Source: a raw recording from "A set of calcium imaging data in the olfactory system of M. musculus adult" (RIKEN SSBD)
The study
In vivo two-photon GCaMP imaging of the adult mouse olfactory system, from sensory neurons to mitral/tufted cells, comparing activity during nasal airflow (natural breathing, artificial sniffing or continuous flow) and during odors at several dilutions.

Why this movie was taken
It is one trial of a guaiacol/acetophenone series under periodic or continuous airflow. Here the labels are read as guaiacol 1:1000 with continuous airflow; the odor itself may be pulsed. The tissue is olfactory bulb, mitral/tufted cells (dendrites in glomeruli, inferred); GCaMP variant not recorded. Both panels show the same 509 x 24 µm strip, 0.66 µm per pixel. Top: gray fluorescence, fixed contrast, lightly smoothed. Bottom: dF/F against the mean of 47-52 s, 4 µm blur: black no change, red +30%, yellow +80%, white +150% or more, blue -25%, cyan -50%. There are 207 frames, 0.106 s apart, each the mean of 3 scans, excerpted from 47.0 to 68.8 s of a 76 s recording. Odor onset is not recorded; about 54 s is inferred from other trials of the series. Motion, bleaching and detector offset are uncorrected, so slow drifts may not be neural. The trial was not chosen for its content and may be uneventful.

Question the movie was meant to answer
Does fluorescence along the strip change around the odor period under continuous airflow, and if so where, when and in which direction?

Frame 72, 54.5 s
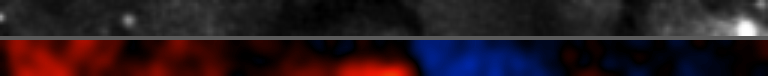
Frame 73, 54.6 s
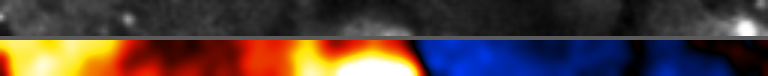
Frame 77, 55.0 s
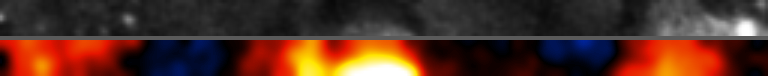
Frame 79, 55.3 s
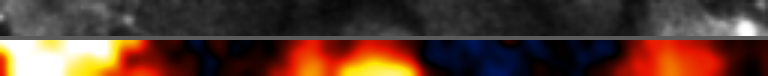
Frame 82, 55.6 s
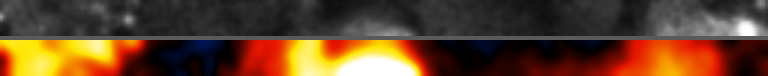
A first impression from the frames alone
A neuropil patch reverses sign: suppressed at odor onset, then slowly recruited into sustained excitation. Seen: at 54.6 s this patch falls with the rest of the neuropil beyond the gap, and it is still below baseline at 55.0-55.3 s. It turns slightly positive by 55.7 s, is clearly raised by 56.9-57.6 s, and stays raised through 61.9 s with only weak volley modulation. The neuropil nearer the gap keeps hovering around baseline or dipping. The notes treat the neuropil beyond the gap mostly as one suppressed unit, so this slow change of sign is not explained. Inference: early fast inhibition overtaken by slow excitation (low-affinity receptor input, external tufted or metabotropic drive), or spread from the late glomerulus next to the bright body.

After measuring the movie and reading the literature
Inhibited patch turns excited and outlasts odor
In two of two trials with the odor guaiacol, a patch of the mouse smell centre that looks like its own glomerulus dimmed for about a third of a second when the odor pulses began, became mildly active over the next one to two seconds, and was brightest just after the pulses stopped.

First, what could not be tested: the cause. No glutamate, sensory-axon, concentration or second-animal data were available, so the reader's proposed sources (low-affinity receptors, external tufted cells, metabotropic receptors) remain open.

In the olfactory bulb each glomerulus gathers input from one receptor type, and neighbours can inhibit one another. The reported sequence, suppression then excitation, is real in one patch, in 2 of 2 guaiacol trials. In trial 62 the patch fell 30% at 54.55-54.9 s, reached +14% by 56 s, +22% late in the train and +31% at 60.5-62 s, and was near baseline by 64-66 s; trial 61 followed the same course. All 24 tiles of the patch show dip and rise in both trials, against 4 of 21 and 0 of 21 inner tiles and none in three acetophenone trials. Alternative baselines keep the sign, and no pixel is clipped.

The dip is not special to the patch: the neuropil nearer the gap dips equally, then stays near baseline. What distinguishes the patch is the later rise. It starts at a border at x 530-550 px where acetophenone also changes sign, excited on the inner side and mainly suppressed on the outer, in 3 of 3 trials. I infer two glomeruli with different tuning; there is no anatomy to confirm it.

Light from the active dark band and late neuropil is the main rival and contributes during pulses: the rise then grows toward that side, and regression on inner and band or late signals removes most of it in the far part of the patch. It fails after the pulses. The far part rises while the band and late neuropil fall, and the absolute rise peaks inside the patch, at 9-10 counts, against 4-5 at the band, in both trials.

The best account is fast inhibition shared with the neighbour plus a slow excitation private to this patch, seen more fully once inhibition lifts (about 0.75). A true offset response is unsettled: beyond the inner patch the step was 1 point in one trial and 10 in the other, near the noise range. Inner tiles also rose after the pulses in trial 62 (15 of 21) but not 61 (1 of 21), so release is not uniform. Slow z-motion is not excluded directly.

Frame averaging cannot create a seven-second rise. The source paper could not be read. The nearest paper opened, PMC8059884, already reports slow, suppressed and biphasic glomerular responses; PMC8578712 shows slow excitation replacing suppression under drugs. What is left is a clean example, from one strip.

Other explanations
R1. Optical bleed or spread from the late glomerulus or dark band (about 0.1 as the whole explanation; a likely contributor during pulses).
- For: gradient at 57-60.4 s (dF versus x R2 0.83 and 0.77; versus resting brightness 0.38 and 0.25). Inner plus band regression leaves small during-odor residuals (R2 0.57 in 62, 0.29 in 61).
- Against: after pulses the rise peaks within the patch. Late falls 40 to 32% and band 119 to 76% at offset in trial 62 while the far sub-ROI rises 16 to 26%. Regression leaves 11-18% at 60.6-62 s.
- Synaptic or dendritic spread from the late glomerulus, as opposed to optical bleed, is untested.

R2. Spatially graded inhibition with no excitation of its own (about 0.05). Against: above baseline for about 7 s in 2 of 2 trials.

R3. Post-inhibitory rebound alone (about 0.05). Against: positive while pulses continue; the inner patch has the same dip with little rise; suppression by acetophenone is followed by no post-pulse rise in 0 of 24 tiles raised in each of 3 trials.

R4. Motion, z-drift or bleaching (about 0.03). Against: small in-plane shifts, near-baseline return by 64-66 s, repeat, border. For: the bright body rises slowly by 10-12%, and the patch sits 4-7% below baseline just before onset. Slow z-motion cannot be excluded directly.

R5. Blood-volume signal (about 0.02): not testable with one channel; the border argues against it.

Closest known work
NEAREST: PMC8059884 (opened, passages), glutamate onto M/T tufts in mouse glomeruli. Same: slow facilitating rises, increases that return slowly after offset, pure suppression (7.2%) and biphasic responses (3.5% of glomerulus-odor pairs), dynamics dependent on glomerulus and odor. Left as new: in one calcium record, a dip of equal size in two neighbouring patches, followed in only one by slow excitation that peaks after the pulses. This is a detail, not a new kind of response. Only passages were read, so it may be there too.

PMC8578712 (opened, passages): suppressive M/T calcium responses were eliminated by APV+NBQX and replaced by a slow tonic increase. Same: slow excitation hidden under suppression. Differs: unmasked by drug.

PMC11908152 (opened, passages): M/T glomeruli that pass from suppressed to excited as concentration rises. Differs: reversal across concentration, not time.

PMC6397952 (opened, passages): M/T cells responding to concentration decrements. Differs: sniff-scale spiking.

PMC3578271 (not opened, abstract only): juxtaglomerular neurons code odor onset and offset. Differs: interneurons.

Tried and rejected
- Bleed as the sole cause: rejected by offset timing and the in-patch peak of the post-pulse rise; kept as a contributor during pulses.
- A haze coefficient fixed at 54.95-55.3 s gave sign-changing values (-0.25 and +0.28) and was not used. Regression with inner plus band or late removed most of the during-pulse rise of the top-far area (residuals -5.3 to +5.2% at 57-60.4 s), so the excitation is more secure after the pulses than during them.
- An off response beyond release of shared inhibition: not secure.
- Pulse amplitude and phase: similar in outer and inner, so no help.
- Latency versus concentration: no other guaiacol concentration offered.
- Excerpting and averaging: each frame is a mean of 3 scans at 0.106 s. This limits the dip to about 3 frames and onset timing to about 0.1 s, but cannot create a 7 s rise. Light smoothing blurs the border. Unsubtracted detector offset scales percentages but not their sign. Single-plane imaging leaves out-of-focus light unresolved.

